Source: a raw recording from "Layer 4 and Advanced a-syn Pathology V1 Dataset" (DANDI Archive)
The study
Alpha-synuclein preformed fibrils (PFFs), which seed Lewy-like aggregates, were injected into mouse primary visual cortex (V1), and neuronal calcium was imaged there in vivo 3-6 months later in layer 4 (Scnn1a-Cre:GCaMP8s mice) and at 11-13 months in Thy1-jRGECO1a mice.

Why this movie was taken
It is one of many runs collected to follow V1 activity; this is a spontaneous activity run, 6 months after injection. The file does not say whether this mouse got fibrils or was a control. Two-photon imaging of GCaMP8s, mainly in layer 4 excitatory neurons, brighter when they fire; aggregates are not labelled. Left: fluorescence, fixed contrast. Right: same field, dF/F against each pixel's 30th percentile in this clip, black 0% to white +52%; fine speckle is noise, embossed edges are tissue motion. Raw rate 10 Hz, 4 frames averaged per movie frame (0.4 s); 150 frames, 0-59.6 s, an excerpt (raw frames 1658-2257 of 3000). Frames were rigidly aligned (largest shift 3 px), resized and smoothed; bleaching not corrected. Scale not recorded; the picture may be rotated or mirrored. The clip was not chosen for its content and may be uneventful.

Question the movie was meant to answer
Which neurons in this field, if any, change in calcium signal during spontaneous activity, when, and are changes isolated or shared?

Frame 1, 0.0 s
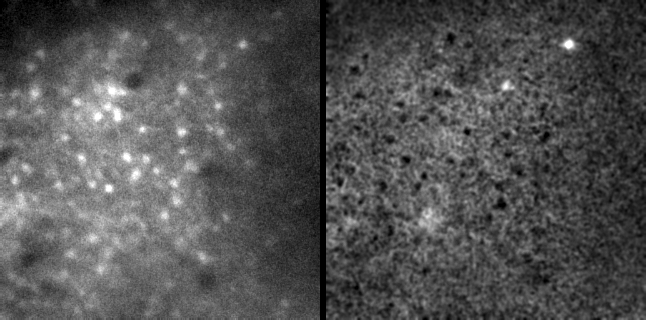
The system is a patch of mouse V1, mainly layer 4 excitatory neurons. These cells normally receive visual thalamic input, amplify it through recurrent connections under local inhibitory control, and pass it to layer 2/3. Without a stimulus, thalamic and cortical input and behavioural state still drive them. Spikes open voltage-gated calcium channels; GCaMP8s binds the incoming calcium and brightens, then fades as calcium is cleared, so it reports firing indirectly. The run asks which cells fire spontaneously, and whether alone or together. Fibril-seeded alpha-synuclein can impair synapses in other work, but this mouse's treatment is unknown and aggregates are invisible here.

At the start, most resolved somata are quiet, but the tissue between them is not: it sits roughly a sixth above its baseline, so dendrites and axons have probably just been active, unless the tissue is slightly displaced. Many somata that are bright in raw fluorescence appear as dark holes in dF/F because they have not shared this rise; their brightness reflects resting indicator level, depth or expression. One neuron at the sparse edge of the labelled population is strongly elevated, by about 50%, and a second, nearer the dense cluster, by about half that. A broader, diffuse rise elsewhere is probably neuropil or an out-of-focus cell. The unlabelled dark gaps are probably blood vessels. One frame cannot date these transients or show that they are coupled.

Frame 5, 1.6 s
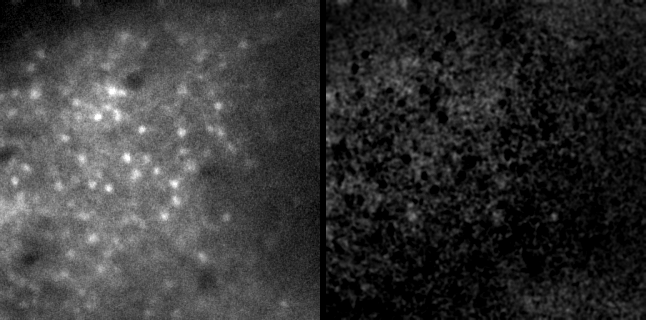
The two active neurons fall back toward baseline as calcium is pumped out of the cytoplasm and GCaMP8s releases it. The edge neuron loses almost half its signal by 0.4 s, is faint by 1.2 s and no longer stands out at 1.6 s; the weaker second neuron also halves by 0.4 s, blends into the raised tissue and is gone by about 1.2 s. GCaMP8s fades faster than this after firing stops in V1 (median half-decay about 0.14 s for jGCaMP8s, PMC10060165), so the tail probably includes a few more spikes. The matched timing allows a shared event near or before the clip began, but two cells cannot prove it.

The tissue between somata also loses signal, mostly after 0.4 s and unevenly: by 1.6 s it is only a few percent above baseline, still slightly raised around the dense cluster. A shared drop in dendritic and axonal input activity would fit, as happens when cortical state changes. However, the somata themselves look dimmer against their surroundings than at 0.0 s, most of all at 1.2-1.6 s, so the tissue is also probably drifting out of its usual focus. No new somatic transient is convincing.

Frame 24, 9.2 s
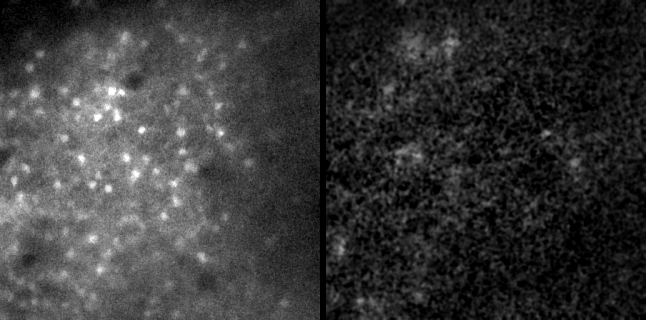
The network alternates between troughs and brief field-wide rises, while two neurons at the field's edges fire on their own schedules. The shared signal falls until about 4.0 s, then rises for single 0.4 s steps at 4.4, 5.2 and 6.8 s, with its lowest point between them at 6.0 s. Most resolved somata do not stand out in these pulses, so they probably reflect synchronous dendritic and axonal activity. They spread even into sparsely labelled tissue, and slight tissue displacement accompanies some of them, so movement remains possible.

One soma cut by the field's edge on the dim, vessel-poorly labelled side climbs from 2.0 s, peaks at 2.4-2.8 s and fades by about 4 s; its truncation leaves some doubt. A second neuron, at the densely labelled border, is weakly raised from 2.0 s, strong from 4.0 to 5.6 s and weak by 6.8 s. Such a plateau suggests repeated spiking, apparently independent of its neighbours.

At 9.2 s several separate spots brighten together, two matching somata at the sparse edge, others diffuse near the dense cluster. Shared input could recruit such a subset. Somata have also become gradually crisper since the start, so a slow return of focus may help them stand out. Persistence and decay would favour firing.

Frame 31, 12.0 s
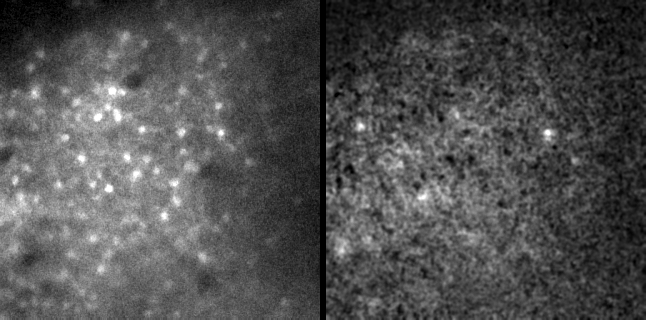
The network drops into a brief trough at 9.6-10.0 s, then a sparse set of neurons fires in overlapping transients. One cell near the densely labelled border, beside the one active earlier, stays visible even in the trough, climbs at 10.8 s and peaks at 11.2 s, then fades as calcium is cleared. Two well-separated neurons, one at the sparse margin and one on the opposite side, also rise at 10.8 s and stay strong through 12.0 s, so their spiking probably continues. The sparse-margin cell is a different soma from the edge neuron that was decaying when the clip began; that one stays silent. A diffuse central spot rises from 11.6 s and is strong at 12.0 s. The opposite-side cell and the central spot match no bright resting soma, so resting brightness is a poor guide to who fires. Three distant cells starting in the same step fit shared thalamic or recurrent drive, but one episode cannot rule out chance.

At 12.0 s the tissue also rises field-wide by nearly a fifth while several somata look darker in dF/F. These somata keep almost their usual contrast in raw fluorescence, so they have probably just not joined a rise in dendrites and axons. Of the 9.2 s spots, mainly the border cell and the sparse-margin cell now look like firing; the diffuse patches remain doubtful.

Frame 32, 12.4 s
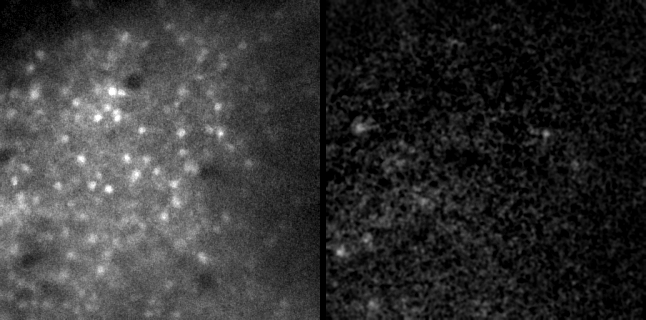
The network's shared elevation collapses within one 0.4 s step, leaving a few raised neurons. Tissue falls from nearly a fifth above baseline to about a twentieth, even on the sparsely labelled side. That speed does not rule out neural activity: in V1, jGCaMP8s fluorescence halves in a median of about 0.14 s after visual drive ends (PMC10060165), so a short volley in dendrites and axons could be mostly cleared by now. The dark soma-sized holes in dF/F vanish with the rise, as they must when surrounding neuropil stops outshining somata that never joined in. Somata are no sharper in raw fluorescence than before, so a focus shift is not needed, though a small one cannot be excluded.

The sparse-margin neuron and its partner on the opposite side dim but still exceed their surroundings, as expected if spiking has slowed and calcium is being cleared. The border cell persists. A neighbour that had begun to rise at 12.0 s now stands out because the background has fallen. The central spot roughly halves, much as the clear neurons do, so activity in a defocused cell or in local processes is plausible. Whether these cells share drive remains unproven.

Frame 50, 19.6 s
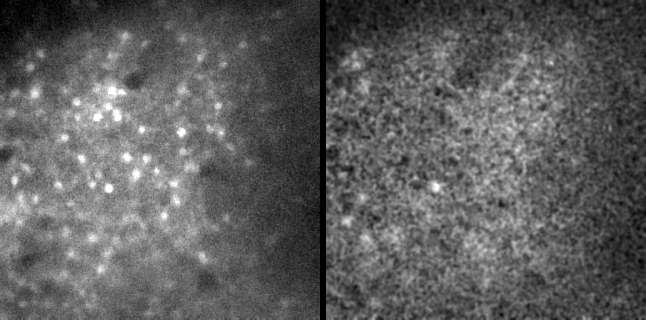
The network passes from a lull into its clearest overlapping somatic activity so far. The sparse-margin neuron stays raised to about 16.4 s, so it probably kept spiking. The border cell fades after about 14 s; its neighbour is active from 14.0 s to past 18.4 s, with peaks at 15.6 and 17.6 s.

At 15.2-15.6 s several cells rise together during a modest field-wide increase. A neuron on the densely labelled side jumps to almost 50% by 15.6 s and fades by 18.4 s. A central, already bright neuron begins its own transient, and another cell on the densely labelled side starts too, growing to a peak at 17.6 s. Their near-simultaneous onset suggests shared thalamic or recurrent input. Tissue edges look embossed at 15.2 s, so slight movement is present, but the cells stay bright for seconds after it passes. The central neuron persists, suggesting sustained firing. Beside it, the diffuse central spot recurs from 15.2 to 17.2 s against low background, so it looks like activity, perhaps in a defocused cell or its processes.

At 19.6 s tissue brightens by over a fifth even where labelling is sparse. Most bright somata keep their contrast in raw fluorescence, so synchronous neuropil activity is more likely than a large focus shift. A few more cells on the densely labelled side appear with it.

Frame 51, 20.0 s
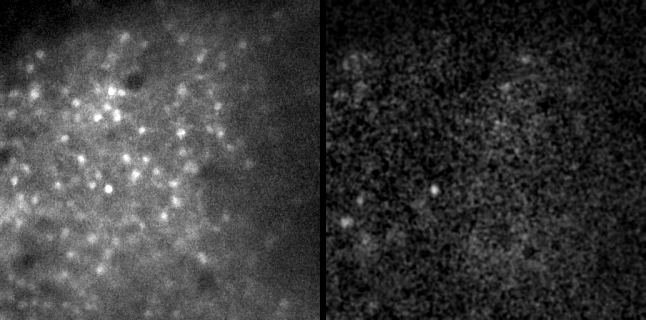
The network's shared elevation collapses within one 0.4 s step, as it did at 12.4 s, while the neurons that were already active keep their signal. The central neuron that began its transient near 15.2 s still stands out strongly almost 5 s later. GCaMP8s should fade sooner after a single short burst, so this cell has probably kept spiking. Two other cells on the densely labelled side also remain raised, more weakly: one has been active since about 15.2 s, the other appeared only with the 19.6 s rise, and its persistence favours recruitment by that event. The earlier border cell is back at baseline. The diffuse patch beside the central neuron is barely above background.

Tissue falls by about two thirds, even where few cells are labelled, as fast clearance after a short volley would produce. Somata are as crisp in raw fluorescence during the rise as after it, and the central soma shifts by only a small fraction of its width, so displacement probably contributed little. A slight residual on the sparsely labelled side fits remaining neuropil calcium. A few faint spots there are too weak to call new firing, so somatic activity still looks sparse even though the neuropil signal is shared.

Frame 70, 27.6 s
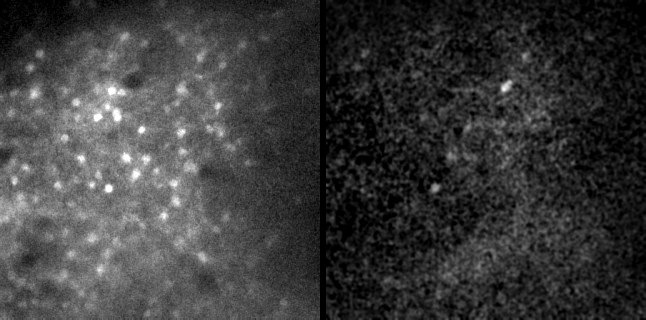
The network keeps firing sparsely and mostly out of step. The two cells on the densely labelled side are largely back to baseline by 21.2 s. The central neuron dims at 21.2 s, is lost at 22.4 s, then returns by 24.0 s and remains raised, so a pause and then renewed spiking probably explain its course. Its loss coincides with a field-wide rise that could mask it, but somata stay crisp then. Of two spots seen at that moment, one is the opposite-side neuron that fired at 10.8-12.4 s, raised again for about a second; the other is brief and doubtful. The diffuse patch beside the central neuron recurs at low background and peaks at 26.4 s, which supports activity in a defocused cell or its processes.

Another cell near the densely labelled border peaks at 24.0 s and fades. A bright resting soma flashes at 26.4 s and is gone by 27.6 s, as expected from a brief burst. At 27.6 s a neuron toward the sparse side, where a faint spot lay from 20.0 s, is strong; it is the second neuron that was decaying when the clip began. Tissue there also rises unevenly, so neuropil activity or movement could contribute. These staggered peaks give little evidence of shared somatic firing.

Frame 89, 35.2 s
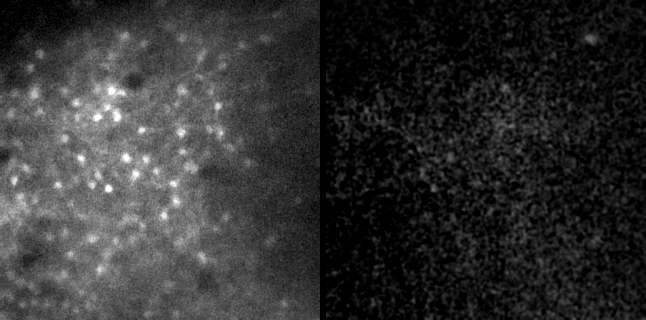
The central neuron dominates this interval with a new burst and then falls nearly silent. Its GCaMP8s signal survives a deep field-wide trough at 28.8 s, rises with a field-wide pulse at 29.6 s, peaks at 30.0 s as that pulse fades, stays strong to 32.4 s and is almost gone by 35.2 s. Because it peaks after the background has fallen, renewed spiking probably topped up calcium still left from earlier firing; the slow decline suggests that spikes tapered off before clearance won.

Several cells share the start of this episode. The neuron toward the sparse side fades to near baseline by 29.2 s, then rises again at 30.0 s and stays raised to about 32.8 s, alongside the central cell. Two cells near the densely labelled border appear at 29.6-30.0 s and are lost by 31.2 s. A diffuse patch at 30.0-31.2 s, without a bright soma, is probably local neuropil or a defocused cell. Overlap this broad, just after a tissue-wide pulse, fits brief shared input, though chance is not excluded. By contrast, a cell at the far sparse edge fires alone: it jumps at 33.6 s and is decaying at 35.2 s.

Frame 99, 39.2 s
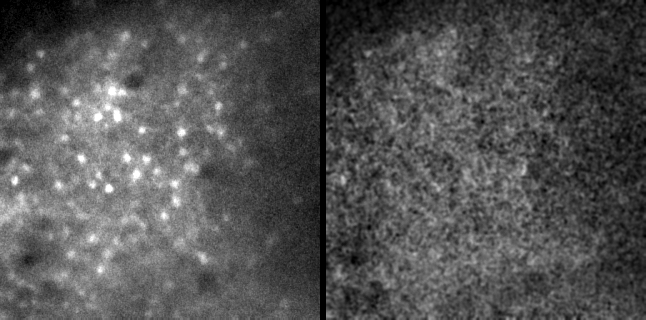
The network stays nearly silent, with small staggered transients, before the whole tissue rises at 39.2 s. The far-edge neuron fades after 36.0 s as its calcium is cleared. A cell beside a dark, probably vascular gap brightens at 36.0 s, survives the deep trough at 36.4 s and weakens to background by 38.4 s, as a brief burst would. A fainter spot near another large gap appears at 37.2-38.0 s, but is too weak to call firm firing. A central bright soma keeps only a trace, consistent with little new spiking.

By 39.2 s tissue brightens strongly, by close to a fifth of its baseline in the labelled region and at the sparse margin alike, while few somata stand out. GCaMP8s can rise this quickly, so synchronous input to dendrites and axons is possible. The somata stay as sharp and contrasted in raw fluorescence as in the quiet frames before, which argues against a large focus shift. Some faint peripheral somata are lost in the brighter tissue, and the vessel-side cell returns only as a rim, so a small displacement may still contribute.

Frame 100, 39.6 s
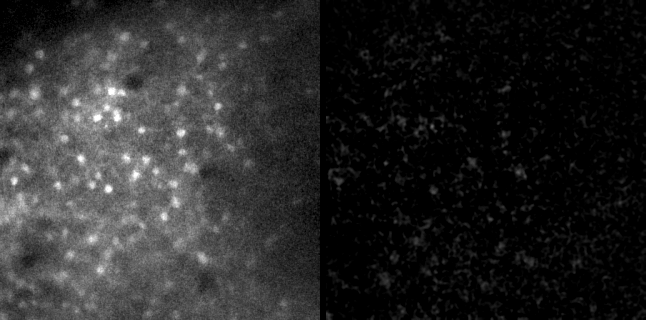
The network's shared elevation vanishes within one 0.4 s step. Across labelled tissue and the sparse margin, dF/F drops to its floor almost everywhere, as after the rises at 12.0 and 19.6 s. The speed of the fall does not settle its cause. In V1, jGCaMP8s fluorescence halves in a median of about 0.14 s after visual drive ends (PMC10060165), so a brief synchronous volley in dendrites and axons could clear this fast; so could a tissue displacement that reverses. The somata were as crisp during the rise as they are now, which leans toward neuropil activity. Some faint peripheral somata return as the surrounding tissue dims.

The vessel-side cell stands out again as a weak, soma-sized spot rather than a rim. It may retain calcium from some further spiking, although a small shift could also restore it. Two central bright somata, including the one that kept a trace earlier, are similarly faint. None is strong enough to call a new burst, so this moment offers no firm evidence of shared somatic firing, only of a shared tissue signal.

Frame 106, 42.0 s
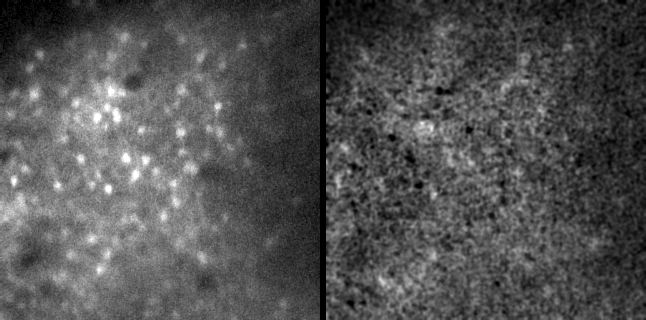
The network stays sparsely active while a tissue-wide signal repeatedly swells and vanishes. It climbs through 40.4 s to 40.8 s, falls to its floor by 41.2 s, then builds again to a stronger rise at 42.0 s. The two rises differ. At 40.8 s somata keep their contrast, so fast synchronous neuropil input is likely. At 42.0 s many somata soften or become dark holes in dF/F, and the whole tissue has shifted slightly sideways, so movement clearly takes part, perhaps together with neuropil activity. The diffuse patch below the dense cluster then is doubtful as firing.

The 41.2 s trough is more informative: three separate bright somata remain faintly raised. The central neuron has shown its trace, with flicker, since 39.6 s, suggesting occasional spikes; the other two stand out together from 40.8 s, in step with the tissue rise, probably after a few spikes each. Their overlap hints at shared drive but is too weak to establish it. The vessel-side cell is lost at 41.2 s and reappears elongated at 41.6 s, so renewed spiking is possible but displacement could mimic it.

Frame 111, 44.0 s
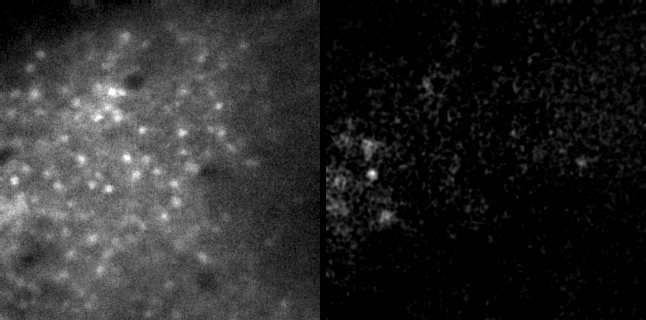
The network produces its largest shared rise so far while the tissue itself is moving, followed by local transients near the densely labelled border. Tissue signal peaks at 42.4 s, a quarter above baseline, then fades over about 1.6 s, lingering longest on the densely labelled side. Somata are still nearly normal at the peak, so shared input to dendrites and axons probably contributed. The graded decline is harder to read: by 43.2-44.0 s the bright somata have lost contrast, and the tissue lies up to about a third of a soma width from its usual position at 43.2-43.6 s. Calcium clearance and displacement are therefore mixed. Muscle movement and arousal often accompany cortical activation, but the movie records neither.

Some local signals outlast the field-wide one. A neuron at the sparse margin jumps at 42.4 s, fades from 43.2 s but is still raised at 44.0 s, as expected of a burst followed by some further spiking. On the opposite side, a diffuse patch, probably defocused cells or local neuropil, is strong to 43.2 s and then weakens. A compact soma below it rises at 43.2 s and is strong from 43.6 to 44.0 s, when the background is almost gone. A fainter neighbouring patch overlaps it. Shared input may have recruited these cells, but their timing differs.

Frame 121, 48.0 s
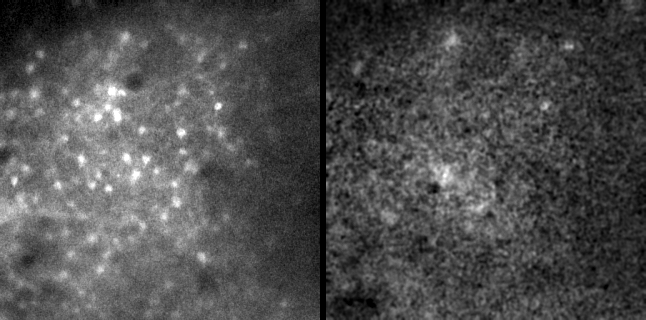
The network fires one brief shared volley, then falls into its deepest lull so far. At 44.4 s tissue rises slightly for one step while several well-separated sites brighten as compact spots: one near the tissue's upper edge, others nearby, the sparse-margin neuron, and the compact soma that rose at 43.2 s, still strong. Somata have regained most of their sharpness, so shared synaptic drive is a good explanation. At 44.8 s most of these spots are weak and by 45.2 s nearly all are gone, as calcium clearance after a short burst would produce. At 45.2 s almost nothing is raised, so sustained firing is not apparent.

From 46.0 s tissue brightens again, first on the densely labelled side, dips at 47.6 s and jumps everywhere at 48.0 s. A diffuse central patch emerges at 46.8-47.2 s, stays clear through the dip and is strongest at 48.0 s. It matches no bright soma, so local dendrites and axons, or a defocused cell, are probable. Its growth fits local recurrent or thalamic drive, perhaps with a change in cortical state. However, the neighbouring bright central soma becomes a dark hole at 48.0 s, so displacement contributes then. Several widely spaced somata also stand out; they may be recruited together, but only persistence and decay would support firing.

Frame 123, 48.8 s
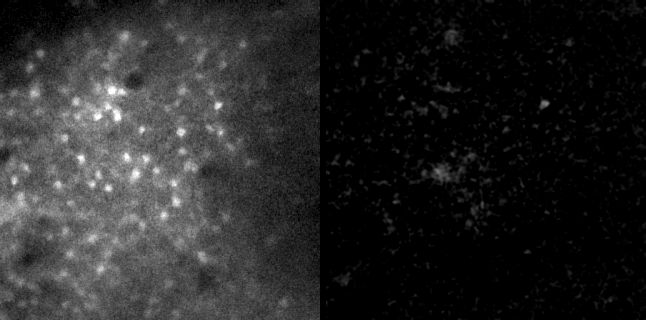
The network's shared signal holds through 48.4 s, already ebbing in the sparsely labelled tissue, then collapses to its floor by 48.8 s, leaving a few weak local signals. GCaMP8s can clear a brief neuropil volley this quickly, but the dark hole at the bright central soma disappears in the same step, so the tissue also probably returned to its usual position or focus. Neural activity and displacement overlapped here, and their shares cannot be separated.

The local activity passes the persistence test better. The diffuse central patch sharpens at 48.4 s and stays faintly raised at 48.8 s, as do a bright neuron toward the sparse side and the site near the tissue's upper edge that joined the 44.4 s volley. These probably hold calcium from recent spiking, and their overlap allows some shared input. The other spots raised at 48.0-48.4 s nearly vanish, so those remain doubtful as firing.

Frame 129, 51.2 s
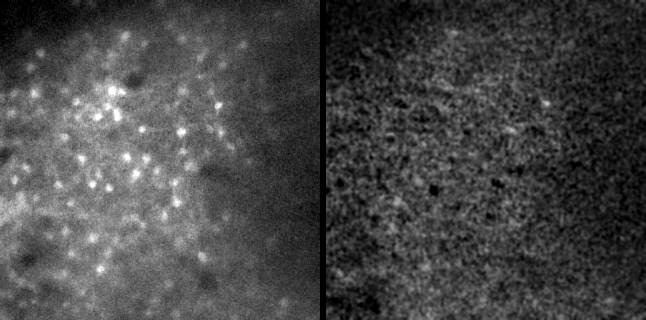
The neurons left active by the last episode mostly fall quiet, and little new firing is clear before another tissue-wide rise at 51.2 s. In the deep trough at 49.2 s only the diffuse central patch, the upper-edge site and, faintly, the neuron toward the sparse side exceed baseline, which supports their having held calcium from recent spiking. The central patch shrinks by 49.6 s and is lost by 50.4 s as calcium is cleared. The upper-edge site outlasts it, weakening only by 50.8 s, so it probably received some further spikes. The compact soma that fired at 43.6 s shows a weak, short transient at 49.6-50.0 s.

Tissue brightens abruptly at 50.0 s and ebbs over two steps, lingering longest on the densely labelled side, so a brief neuropil response is likely. The stronger 51.2 s rise turns two bright somata into dark holes and softens others, while most keep their contrast, so a small displacement accompanies it; the rise may still be largely neuropil. The sparse-side neuron reappears then; renewed spiking and movement are not yet separable.

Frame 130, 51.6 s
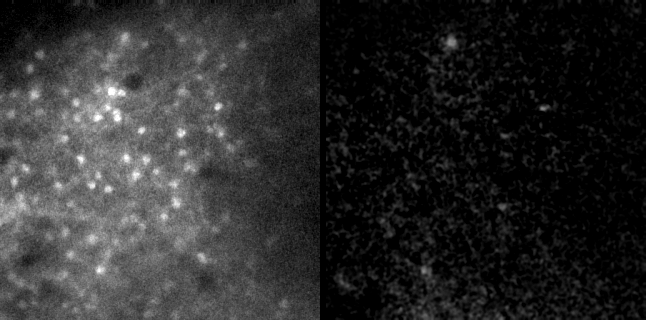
The network's shared elevation disappears within one 0.4 s step, leaving only a few local signals. Tissue falls nearly to its floor even where labelling is sparse, which fits quick clearance of a short neuropil volley. The dark holes at the bright somata vanish at the same time, so tissue position also changed, and the two contributions cannot be divided. A faint residue, clearest at the tissue margin opposite the upper edge, could be decaying neuropil calcium or incomplete return.

The upper-edge site is the best candidate for firing: it stands out as a compact, soma-sized spot after weakening at 50.8 s, so its cell probably spiked again and topped up its calcium. The sparse-side neuron keeps only a thin, flattened strip, and a second bright soma is raised mainly along one side. Slight displacement could shape both. Still, the sparse-side cell's signal outlasts the tissue rise, so some renewed spiking at 51.2 s is plausible. The near-silence elsewhere gives no firm evidence of shared somatic firing.

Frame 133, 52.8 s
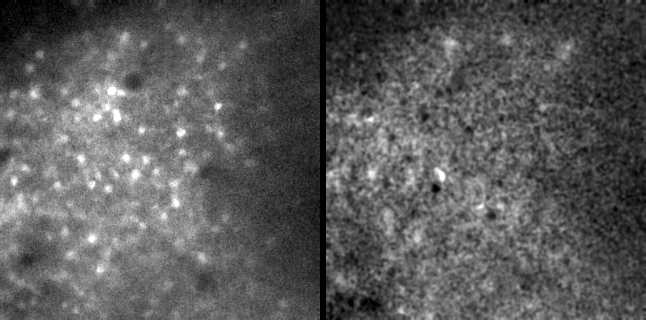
The network sinks into another near-silent trough at 52.0 s, then its tissue signal begins rising at 52.4 s and surges across the field by 52.8 s. In the trough the upper-edge site is still raised but weaker, as expected if its calcium is being cleared with little further spiking. The sparse-side neuron is small but more compact than the strip it showed at 51.6 s, which makes residual calcium more plausible. Neither dominates once the background rises, though both remain above their surroundings.

Synchronous dendritic and axonal input could drive the two-step climb. However, several somata darken below their surroundings at 52.8 s, and the central bright soma becomes a sharp hole beside an elongated bright spot. Cells moving into and out of focus probably explain that pairing and part of the surge. One compact spot toward the densely labelled side is the soma that fired at 43.6 s, so renewed spiking there is plausible. The other spots on that side, and a diffuse patch near the sparse end of the upper edge, appear only now, so decay after the surge must show whether those cells fired.

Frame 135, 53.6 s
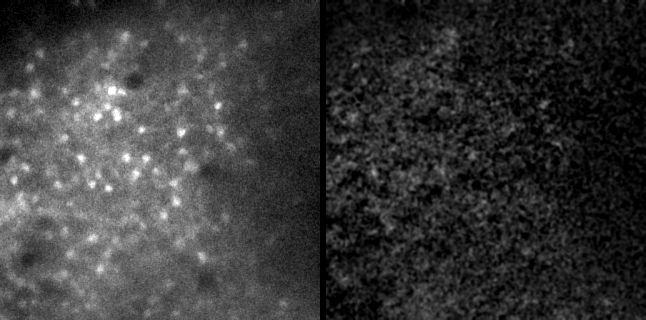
The network's shared signal drains away in two steps, leaving a low background. At 53.2 s the sparsely labelled tissue has already dimmed while the densely labelled side lingers; by 53.6 s only a few percent remain, again mostly there. This graded, uneven fall fits calcium clearance from dendrites and axons, although displacement clearly shaped the surge. The soma that had become a dark hole is crisp again at 53.6 s, while the bright spot beside it is gone, as expected if two cells at different depths swapped in and out of focus. That bright spot therefore gives no good evidence of firing.

Two sites pass the decay test better: the compact spot toward the densely labelled side, at the soma that fired at 43.6 s, and the upper-edge site both weaken gradually and leave a trace at 53.6 s. A further brief burst in the first, and fading activity in a cell or local processes at the second, are probable. Their overlap is too faint to establish shared drive.

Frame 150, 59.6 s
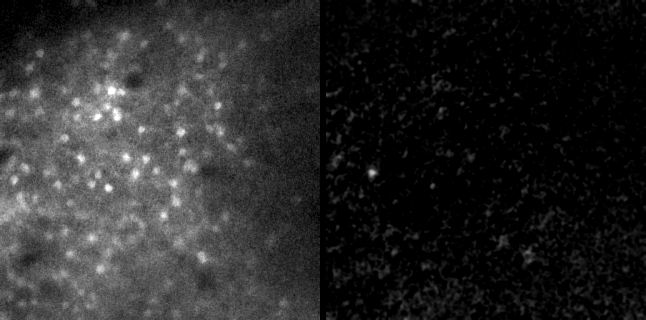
One neuron now carries most of the network's clear firing. The compact spot on the densely labelled side, only a trace at 53.6 s, rises again from 54.8 s, is strong at 55.6 s, peaks at 57.2-57.6 s, drops at 58.0 s and climbs to its highest level, about 50%, at 58.8 s. It still stands out at 59.6 s, when nearly all tissue is at its floor. The dips and recoveries suggest repeated bursts topping up calcium, so the cell that fired briefly at 43.6 and 52.8 s has entered a longer active period. Its soma is dim at rest, so a low baseline may enlarge its dF/F.

The tissue pulses field-wide at 54.8, 56.0 and 58.4 s, and some cells start with the first: two spots toward the margin opposite the upper edge rise from 54.8 s, peak at 55.6 s and fade by about 57 s, and the bright neuron toward the sparse side brightens too. The vessel-side neuron that fired at 36.0 s is active again at 56.8-57.6 s, then fades. An edge spot raised from 57.2 s peaks at 58.4 s and is gone by 59.2 s, as a brief burst would be.

The clip therefore ends as it mostly ran: a few somata firing on their own schedules, some recruited with tissue-wide pulses whose origin is not fully settled.

